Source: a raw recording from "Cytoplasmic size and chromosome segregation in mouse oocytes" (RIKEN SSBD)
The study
The authors artificially halve or double the cytoplasm of mouse oocytes, film controls alongside, and ask whether cytoplasmic size affects the spindle, which has no centrosomes, and chromosome segregation in meiosis I.

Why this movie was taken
It is one of many live confocal recordings made to compare meiosis I between oocytes of different cytoplasmic size. Whether this oocyte is halved, doubled or a control was not recorded, nor was the stage at the first frame. Left panel: fluorescence, a maximum projection of 11 planes 4 µm apart; green (EGFP) is probably spindle microtubules and magenta (mCherry) probably chromosomes, both inferred because the archive names no markers. Right panel: transmitted light, middle plane only. 199 frames, about 4.87 min apart, 0 to 963.9 min; 34 are missing and black. Scale 0.119 µm per pixel, each panel about 53 µm wide, so a whole oocyte may not fit. Jumps of the whole field are probably the microscope re-centring. Images are smoothed, gamma 0.8, with fixed contrast per channel, so a weak channel may be mostly background; bleaching is uncorrected. The projection hides depth.

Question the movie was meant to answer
How do the spindle and chromosomes behave over time in this oocyte, for comparison with oocytes of other cytoplasmic sizes?

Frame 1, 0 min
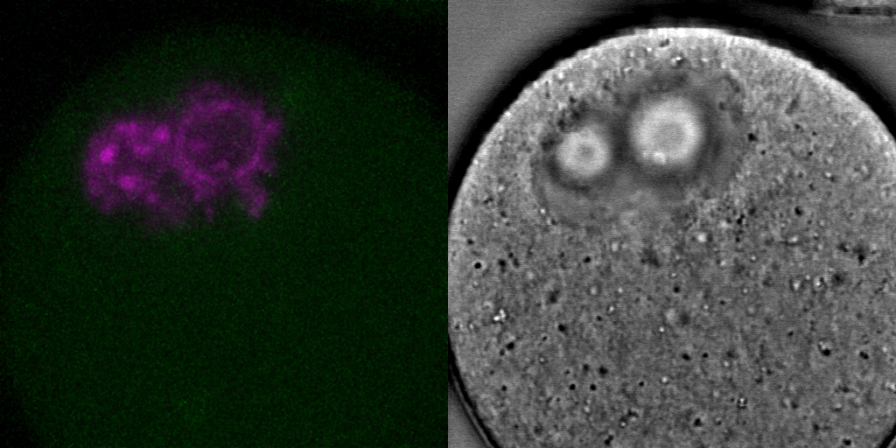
This mouse oocyte appears to be still in prophase I, or just at its exit, with nucleoli present and no spindle yet. Two round, refractile bodies, most likely nucleoli, sit in a faintly outlined nuclear area near the cortex. The probable chromatin marker fills a lobed region about 23 µm wide, wrapping one nucleolus as a ring and forming bright clumps by the other, so the chromosomes are not yet compact, separate bivalents. Ringed chromatin is typical of full-grown oocytes competent to mature. The two lobes could be one distorted germinal vesicle or two abutting nuclei, and an intact envelope cannot be confirmed. The probable microtubule marker is weak and diffuse in the cytoplasm, with no array near the chromatin.

In other work, Cdk1 activation breaks the envelope down, and microtubules then grow from acentriolar organizing centres and around chromatin, sorting into a bipolar spindle. Bivalents align, the spindle moves to the cortex, and anaphase sends half the chromosomes into a polar body. The experiment asks how cytoplasmic volume affects this, since a larger volume supplies more spindle material but may dilute nuclear or chromatin-derived signals. The visible curvature suggests a diameter near 60 µm against a usual 70–80 µm (PMC4728387), which would fit a halved oocyte. Another oocyte recorded in this set is about 61 µm across, however, so size alone does not identify the treatment.

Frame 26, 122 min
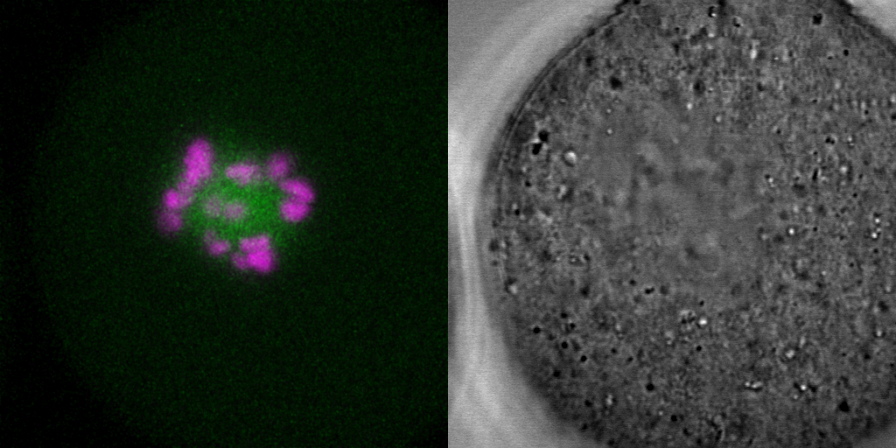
The oocyte has resumed meiosis and reached early prometaphase, with the bivalents carried to the outside of a young, probably still apolar microtubule ball. At 19 min one clear zone still enclosed both nucleoli, favouring a single germinal vesicle over two nuclei. By 39 min the nucleoli were fading and the chromatin had condensed into threads, and by 58 min the nucleoli were gone and the chromatin was a tight mass, so the envelope probably broke down around 25–40 min.

The microtubule marker was only faint beside the chromatin at 58 min but surrounded its two clumps by 83 min, as expected if chromatin-driven Ran-GTP and acentriolar organizing centres promote assembly. Between 83 and 122 min the clumps opened into separate bodies ringing the microtubules, about 18 µm across. In other mouse oocytes, chromosome-arm forces push bivalents outward into such a belt before bipolarity; that is probably happening here. No two poles are visible.

The chromosomes have also left the cortex: the nucleus lay about 17 µm off the oocyte's centre, and the new array is only about 7 µm off it. Cytoplasmic transport after envelope breakdown could centre them, although rolling may exaggerate the shift.

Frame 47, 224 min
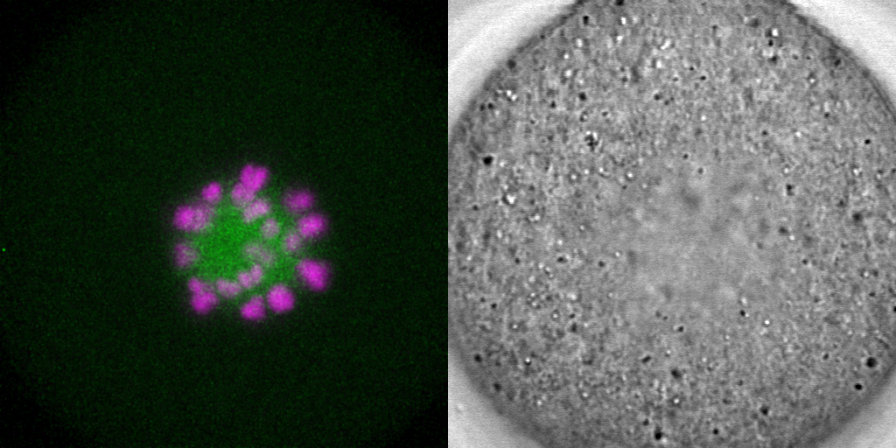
The oocyte remains in prometaphase: its bivalents have finished separating and now sit around a fuller microtubule mass, but have not aligned on a plate. By 175 min the clusters left at 122 min had opened into well-spaced bodies, and since then the array has stayed about 18 µm across with only local rearrangement. The microtubule marker has become stronger and the mass rounder, suggesting continued polymerization or bundling.

Some bivalents lie over the microtubules, mostly on one side since 190 min, while the opposite side is a clear, dense microtubule area. This fits a tilted belt seen partly from a pole, but also an incomplete shell around an apolar ball, so bipolarity cannot be judged. Slow bipolarization without centrosomes is normal in mouse oocytes.

In projection, the array now lies nearer the oocyte's centre than at 122 min, though rolling could mimic this. The better-exposed outline suggests about 59 µm, again compatible with, but not proof of, a halved oocyte.

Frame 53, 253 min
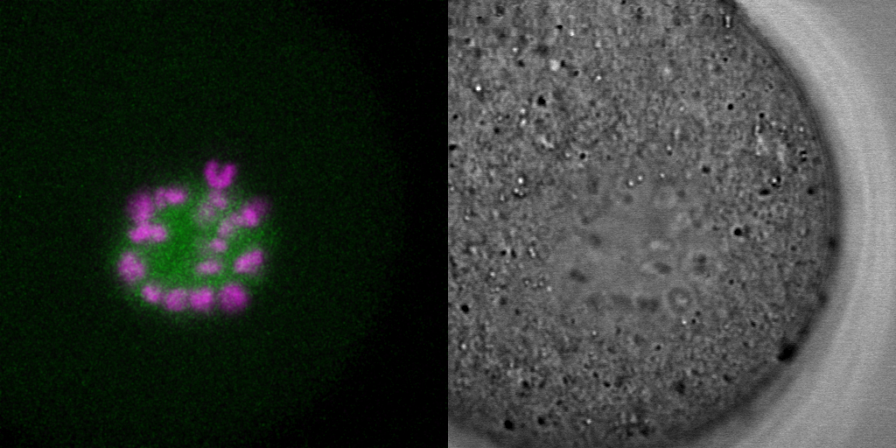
The oocyte is still in prometaphase, but its bivalents now look more like a belt than a shell. From 234 to 248 min most sat at the rim of a dense microtubule core, with only a few projected over it. An evenly covered ball should place many there, so this favours a belt viewed roughly end-on, without proving that two poles exist.

The belt seems to turn or reorganize: one bivalent near the core's centre at 234 min appeared progressively nearer one side by 243 min. By 253 min the ring was irregular, with a row along one edge and others across the core, probably through tilting plus chromosome movement on unstable microtubules. One V-shaped bivalent now protrudes, probably still weakly attached. The microtubule marker looks weaker and spreads past the belt, which could be early elongation or a depth effect.

The array remains about 18 µm wide but has begun to leave the oocyte's centre: it lay about 3 µm off centre at 224–229 min and is about 7.5 µm off at 253 min, while its distance to the nearest cortex has fallen from about 27 to 22 µm. This is probably the start of spindle migration, which in other mouse oocytes is driven by actin, although some rolling could contribute.

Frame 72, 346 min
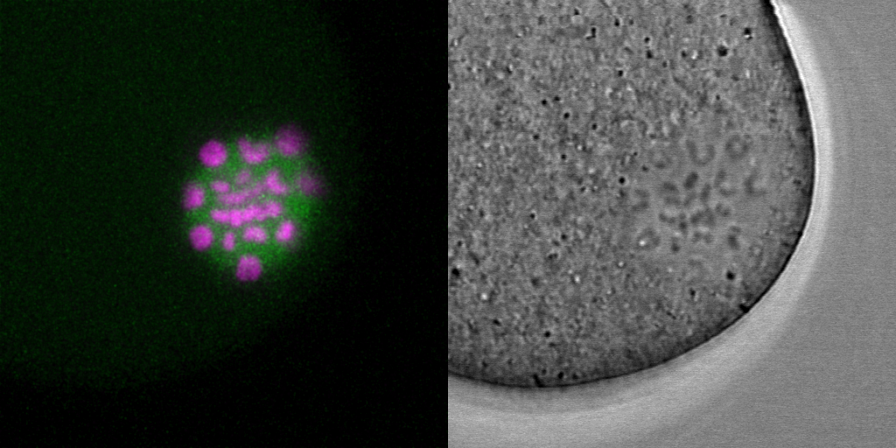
The oocyte is probably finishing congression: its bivalents have gone from a hollow belt to a filled disc, as expected of a forming metaphase plate seen nearly along the spindle axis. Bivalents entered the microtubule core between 268 and 302 min. By 331–346 min small ones lay in central rows, with larger ones around them. Inner and outer bivalents share one transmitted-light plane, which favours a disc over a shell. In other mouse oocytes, belt bivalents move inward as the spindle becomes bipolar, through repeated attachment and correction.

At 302 min the microtubule marker extended past both flanks of a narrower chromosome group, suggesting a tilted bipolar spindle, though no poles are resolved. The V-shaped bivalent probably joined the rim by about 282 min. Anaphase has not begun.

The spindle has meanwhile moved to one side of the oocyte. Its centre lies about 12 µm from the nearest visible cortex, down from 22 µm at 253 min, and 17 µm or more from the oocyte's centre, with most of the change before 290 min. That is roughly four hours after probable envelope breakdown, when migration starts in other mouse oocytes (PMC6168559). Rolling may add to the apparent shift but probably does not explain all of it, and movement along an end-on spindle axis would be hidden.

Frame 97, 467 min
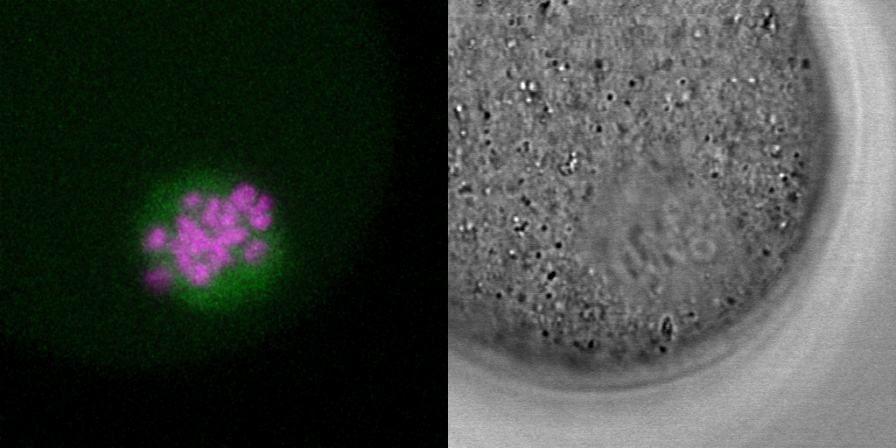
The oocyte has reached metaphase I or is very close to it: the meiotic spindle is now bipolar, and its bivalents lie across its middle. As the spindle tilted from the end-on view at 346 min, the bivalents became parallel streaks by 409 min and a band about 16 µm long by 433 min, with the microtubule marker on both sides over about 20 µm. This supports the earlier disc reading, though neither pole is sharply resolved.

The streaks run across the band, as expected of bivalents stretched between poles while chiasmata and cohesin hold homologues together. By 467 min the chromosome group looks broader and one body appears as a ring, probably a bivalent with two chiasmata. Retilting explains the broadening better than lost alignment, but some outer bivalents may still be off the plate. No separating sets are visible, so anaphase has not begun.

The spindle excludes granules from its surroundings and remains roughly 14 µm from the nearest visible cortex, so further migration is not evident, although defocus blurs that edge.

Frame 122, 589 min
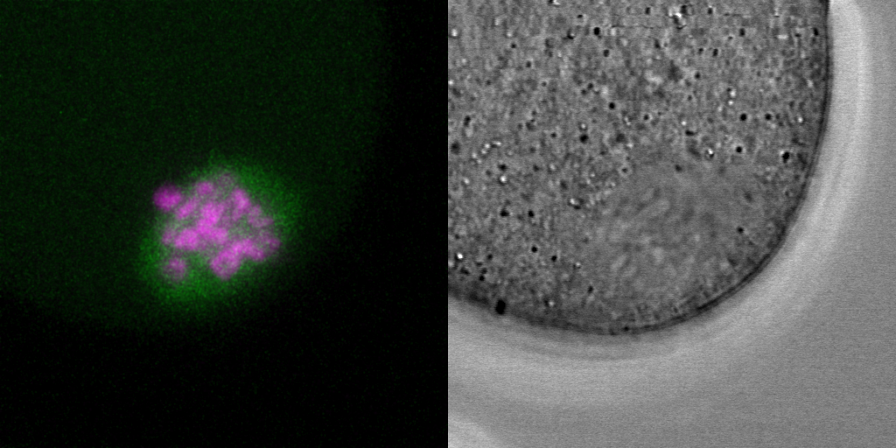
The oocyte remains in metaphase I, and its bipolar spindle has probably come closer to the cortex. By 506 min the bivalents again formed a plate about 16 µm long, with the probable microtubule marker on both sides across about 20–22 µm. This confirms that the broad groups at 467 and 487 min were mainly tilted plates, although some bivalents still sit at the edge. Their stretched streaks imply homologues still joined by chiasmata. No separating sets are visible about nine hours after probable envelope breakdown, so the checkpoint may still hold APC/C in check.

Between 511 and 540 min the distance from spindle centre to cortex fell from about 16 to 10.5 µm and has since stayed there, and the granule-poor zone now almost reaches the membrane. In other mouse oocytes, actin drives such migration. However, the projected spindle axis also turned, from pointing at this cortex to lying roughly along it, so oocyte rolling could explain part of the approach.

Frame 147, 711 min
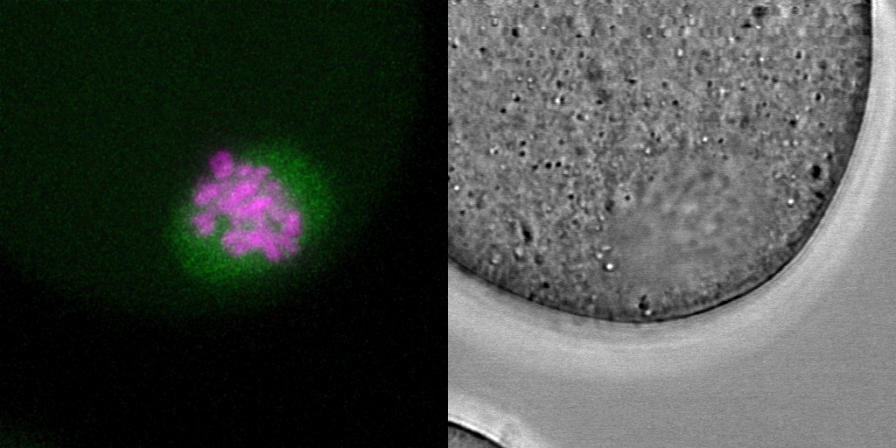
The oocyte is still in metaphase I, with a well-ordered bipolar spindle now lying near the cortex and not moving detectably closer. At 652 and 672 min the spindle came nearly side-on: the bivalents formed a single plate about 15 µm long and 5 µm thick, with the probable microtubule marker on both sides over about 23–24 µm. Earlier near-side-on views gave about 21–22 µm, so the spindle has lengthened little, and foreshortening could explain the difference. The ends are broad, as expected of a barrel-shaped spindle without centrosomes.

The rounded bivalent protruding at 589 min probably persists to 711 min. Side-on it lies at the plate's edge, not near a pole, so it is more likely peripheral than uncongressed. By 691–711 min the disc had retilted, so the spindle or whole oocyte still turns, but its centre stays about 11 µm from the cortex.

No homologue sets have separated some 11 hours after probable envelope breakdown, past the 7–9 hours at which anaphase followed in one live-imaging study of mouse oocytes (PMC6168559). Persistent checkpoint signalling may be delaying anaphase; in other work, smaller cytoplasm makes it more stringent. Imaging stress is an alternative.

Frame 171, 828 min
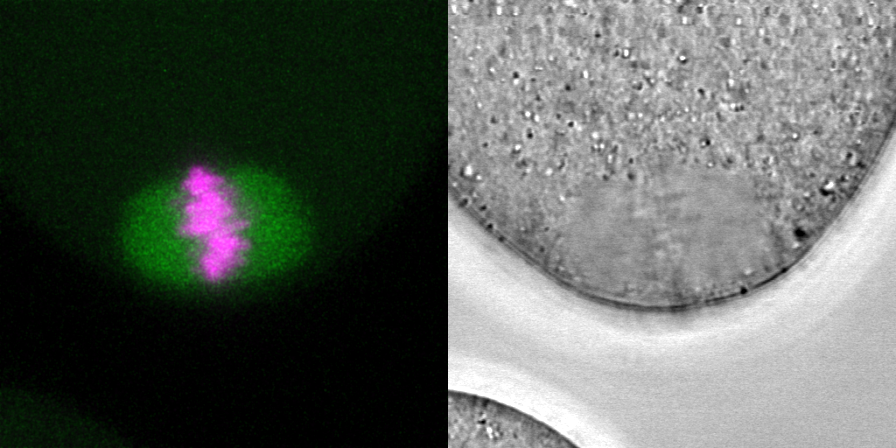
The oocyte is still in metaphase I, but its bivalents now form a compact plate with no clear outlier. As the spindle turned from oblique at 711 min to nearly side-on at 828 min, the chromosome group narrowed to a band about 14 µm long and 5 µm thick. The probable microtubule marker forms two broad halves spanning about 23 µm, and its stronger signal could reflect denser microtubules or simply this orientation and depth. The rounded bivalent stayed at the plate's edge through 789 min and no longer protrudes, so it has joined the plate or is hidden by projection.

The spindle lies along the cortex, its centre still about 10–11 µm away, so migration has probably stalled. The cortex beside it now curves more sharply between flatter flanks, possibly from early cortical remodelling, though rolling could expose a different profile.

Homologues remain together about 13 hours after probable envelope breakdown, beyond the usual 7–10 hours in mouse oocytes. With alignment apparently good, continued checkpoint signalling from subtle attachment errors, or imaging stress, may explain the delay.

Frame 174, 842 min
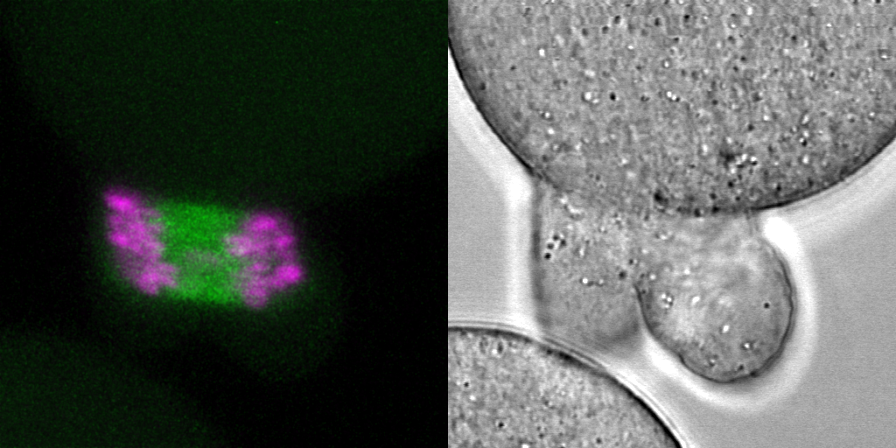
The oocyte has entered anaphase I, ending its long metaphase: APC/C has presumably activated separase, which cleaves arm cohesin and lets homologues part. Between 828 and 832 min the single plate split into two sets about 7 µm apart, reaching 11 µm at 837 min and 15 µm at 842 min. Most chromosomes left together, but chromatin still joined the sets in places at 837 min, and a fainter patch stays in the midzone at 842 min, so part of the group is separating late. Spindle length stayed about 24–26 µm, so most separation was poleward movement rather than elongation. The probable microtubule marker has meanwhile shifted from the poles into a dense midzone between the sets, which may position the furrow.

The cortex beside the spindle bulged by 832 min, its midpoint dented, and two lobes have since grown around a deepening cleft. This supports early remodelling at 828 min. Because the spindle lies along the cortex, both sets probably signal to nearby actomyosin, and both now lie outside the oocyte's rounded outline. Normally one set stays inside, so a later rotation or retraction of one lobe may be needed; neither is visible yet.

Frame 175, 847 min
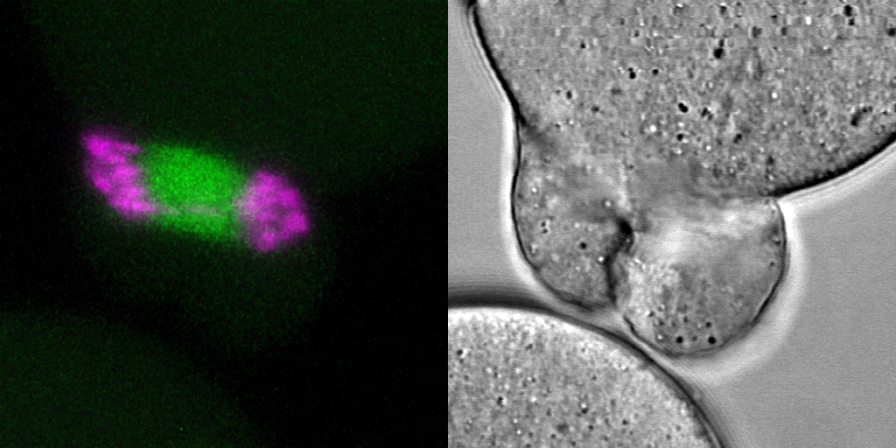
The oocyte has moved into late anaphase I, where its spindle now elongates. In under five minutes the homologue sets went from about 15 to 18–19 µm apart and total length from about 24 to 28–29 µm, so pole separation now adds to poleward movement, probably through sliding of midzone microtubules. Each set has drawn in slightly, and the dense midzone now fills a wider gap.

The chromatin left in the midzone has drawn out into two pieces in line: a tapered tail reaching in from one set, and a thin rod about 5 µm long lying beyond its tip, closer to the other set. Together they carry at most a few chromosomes' worth of signal. A homologue pair that separated late would look like this, as would long arms still being resolved or a stretched bridge that has just parted; the projection cannot tell these apart.

Both lobes have rounded, and the cleft between them looks longer, its inner end still meeting the midzone in projection. This fits furrowing cued by the midzone, yet the lobes share a broad base open to the oocyte. Neither has retracted and the spindle has not turned perpendicular to the cortex, so the polar body is not yet defined.

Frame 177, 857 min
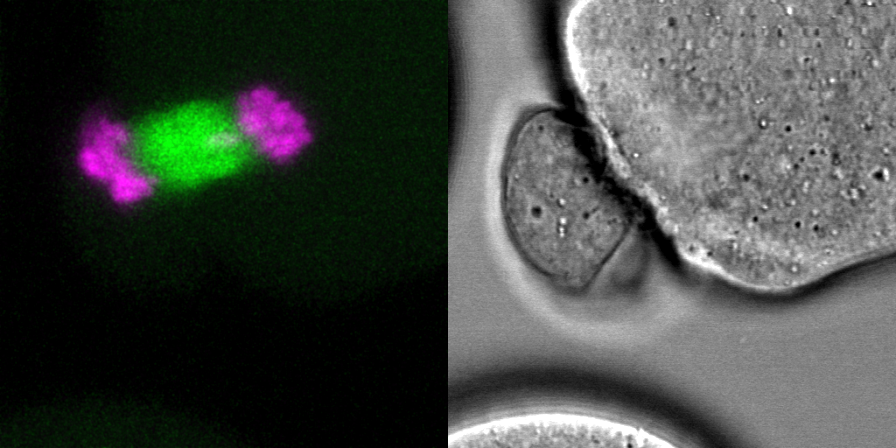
The oocyte has resolved its two-lobed cortex into an asymmetric division, with one lobe forming the first polar body and the other drawn back into the oocyte. By 852 min a sharp boundary had cut in along the polar-body lobe's base, and by 857 min the second lobe had flattened to a shallow bulge. This is the retraction and rotation anticipated earlier, although a focus shift or rolling may exaggerate it. It resembles anaphase II in other mouse oocytes, where two protrusions form over a cortex-parallel spindle and the one over the retained set collapses as the spindle rotates (PMC8448345).

The spindle has turned by about 25°, so its axis now crosses the new boundary, with one homologue set in the polar body and the other in the oocyte. Uneven cortical contraction probably pushed one end inward. The sets are only slightly farther apart, about 20 µm, so separation has slowed.

The midzone remains dense and about 9 µm wide, so the furrow has not visibly pinched it and cytokinesis is probably incomplete. The midzone chromatin has moved with the oocyte set: at 852 min it was an elongated body reaching toward that set, and by 857 min it is a compact body about 4 by 3 µm at that set's edge, with roughly one chromosome's signal. It is probably a lagging chromosome or arm being drawn into the oocyte set, while the tail on the polar-body set has shortened.

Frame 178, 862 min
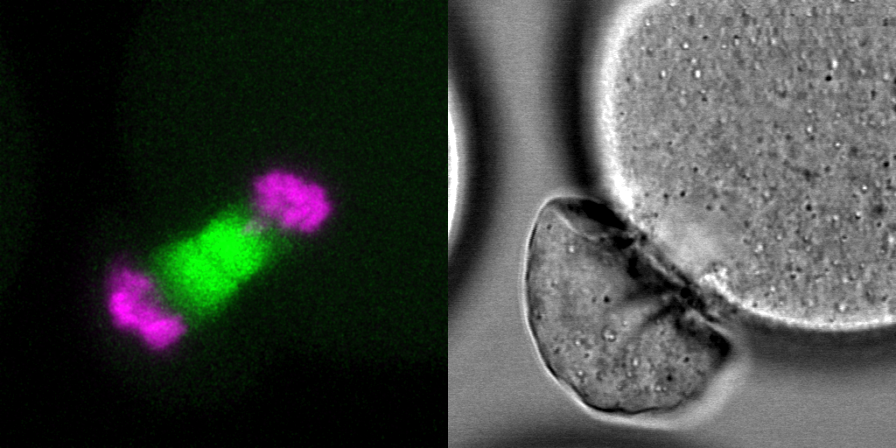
The oocyte is carrying its asymmetric division further, rounding up as the first polar body enlarges and the spindle swings toward perpendicular to the division boundary. The retracted lobe's bulge has gone and this cortex is smoothly curved. The axis now meets the boundary at roughly 75°, up from about 60°; some of its 25° turn is rolling, because the boundary turned too.

The homologue sets are about 21–22 µm apart, so elongation continues slowly, though less foreshortening could add to this. The boundary crosses the midzone near its middle, where central-spindle signals probably guide actomyosin. Creases fan from the polar body's base, suggesting contraction, but the midzone is still about 8–9 µm wide, so cytokinesis is incomplete.

The residual chromatin patch has moved to the oocyte-side edge of the midzone, almost touching that set, which favours late rejoining over a persistent bridge. The polar body profile, about 27 by 17 µm, is large for this oocyte; reduced cytoplasm could explain that, but focus may exaggerate its growth.

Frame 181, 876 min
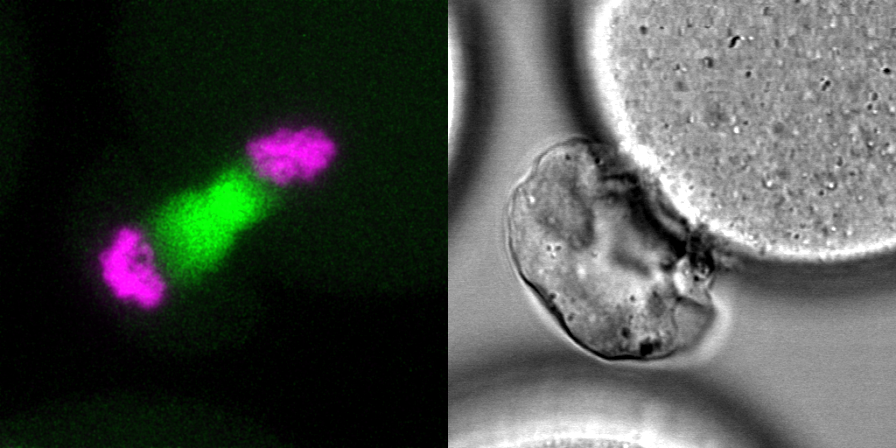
The oocyte has moved from elongating its anaphase spindle toward closing off the polar body, with the midzone beginning to compact at the division boundary. The probable microtubule marker, nearly uniform across the midzone at 862 min, has concentrated into a dense core about 6 µm wide where the boundary crosses, while the polar-body half stays broader and dimmer. A constricting actomyosin ring pressing antiparallel microtubules together, as in midbody formation, probably explains this, although scattering through the folded polar body could dim that half. The wide bundle remains continuous, so cytokinesis is incomplete.

The homologue sets are now about 23 µm apart, so separation continues slowly, and the spindle axis has stopped turning. The residual chromatin patch was no longer distinct by 867 min, supporting late rejoining of the oocyte set, though it could be too faint to detect.

The polar body has not grown, but its surface is now folded and irregular. A rounded outline at its margin at 867 min was gone by 876 min, possibly a transient bleb or fold, as expected of a contractile, unsettled cortex.

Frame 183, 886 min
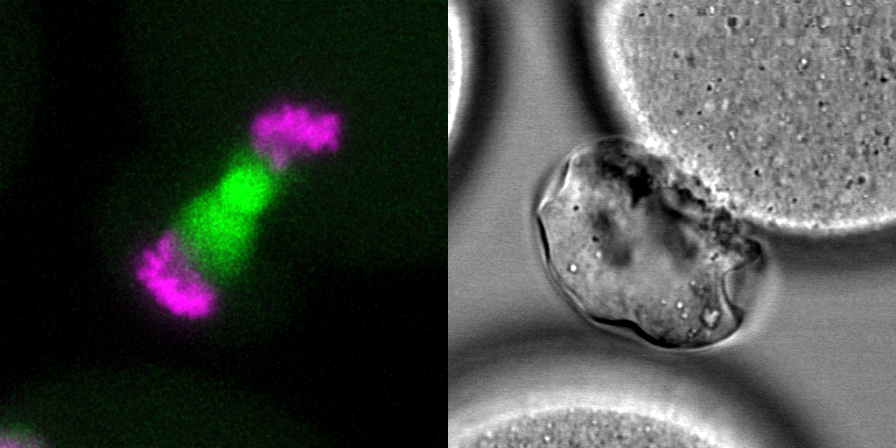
The oocyte is now completing cytokinesis rather than separating chromosomes further: the homologue sets stay about 23 µm apart, while the midzone keeps compacting at the division boundary. The probable microtubule marker has gathered into a rounder, brighter core still about 6 µm wide, with a notch where it meets the polar-body half, and that dimmer half has narrowed from about 11 to 9 µm. Contractile-ring closure and antiparallel bundling probably drive this, but the midzone remains continuous and far wider than a mature midbody, so the polar body is not sealed.

The spindle axis has resumed turning, by about 15°, and now meets the boundary at roughly 80–85°; the boundary turned about half as much, so rolling explains part of it. The polar-body set now forms a crescent facing the midzone, possibly only a new viewing angle.

A dim chromatin tail projects from the oocyte set toward the midzone, so the earlier residual chromatin may have rejoined incompletely and trails as a late arm. The polar body stays similar in size, its folds still shifting.

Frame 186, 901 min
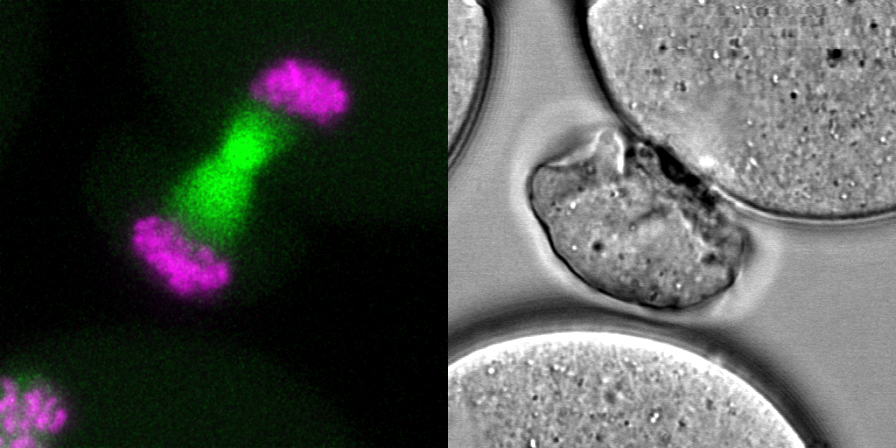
The oocyte is still pinching its central spindle while the homologue sets stay about 24–25 µm apart. Their slight gain over 886 min is within the scatter between frames and could be reduced foreshortening, so separation has largely paused. The probable microtubule marker has changed from a round core with a notch into a smoother hourglass, with a waist about 5 µm wide that flares toward both sets. This fits continued squeezing of antiparallel microtubules by the contractile ring, but the bundle remains continuous, so the polar body is not sealed.

Both sets now form compact bars facing each other, with the axis nearly perpendicular to the division boundary. The oocyte set's chromatin tail is no longer distinct, favouring late rejoining of the trailing arm, though overlap could hide it.

The polar body's side pocket has smoothed out, while a cleft has opened at its opposite shoulder, next to the oocyte. Ongoing cortical contraction probably shifts these folds. Its profile looks shallower, but a focus change prevents reading this as lost volume.

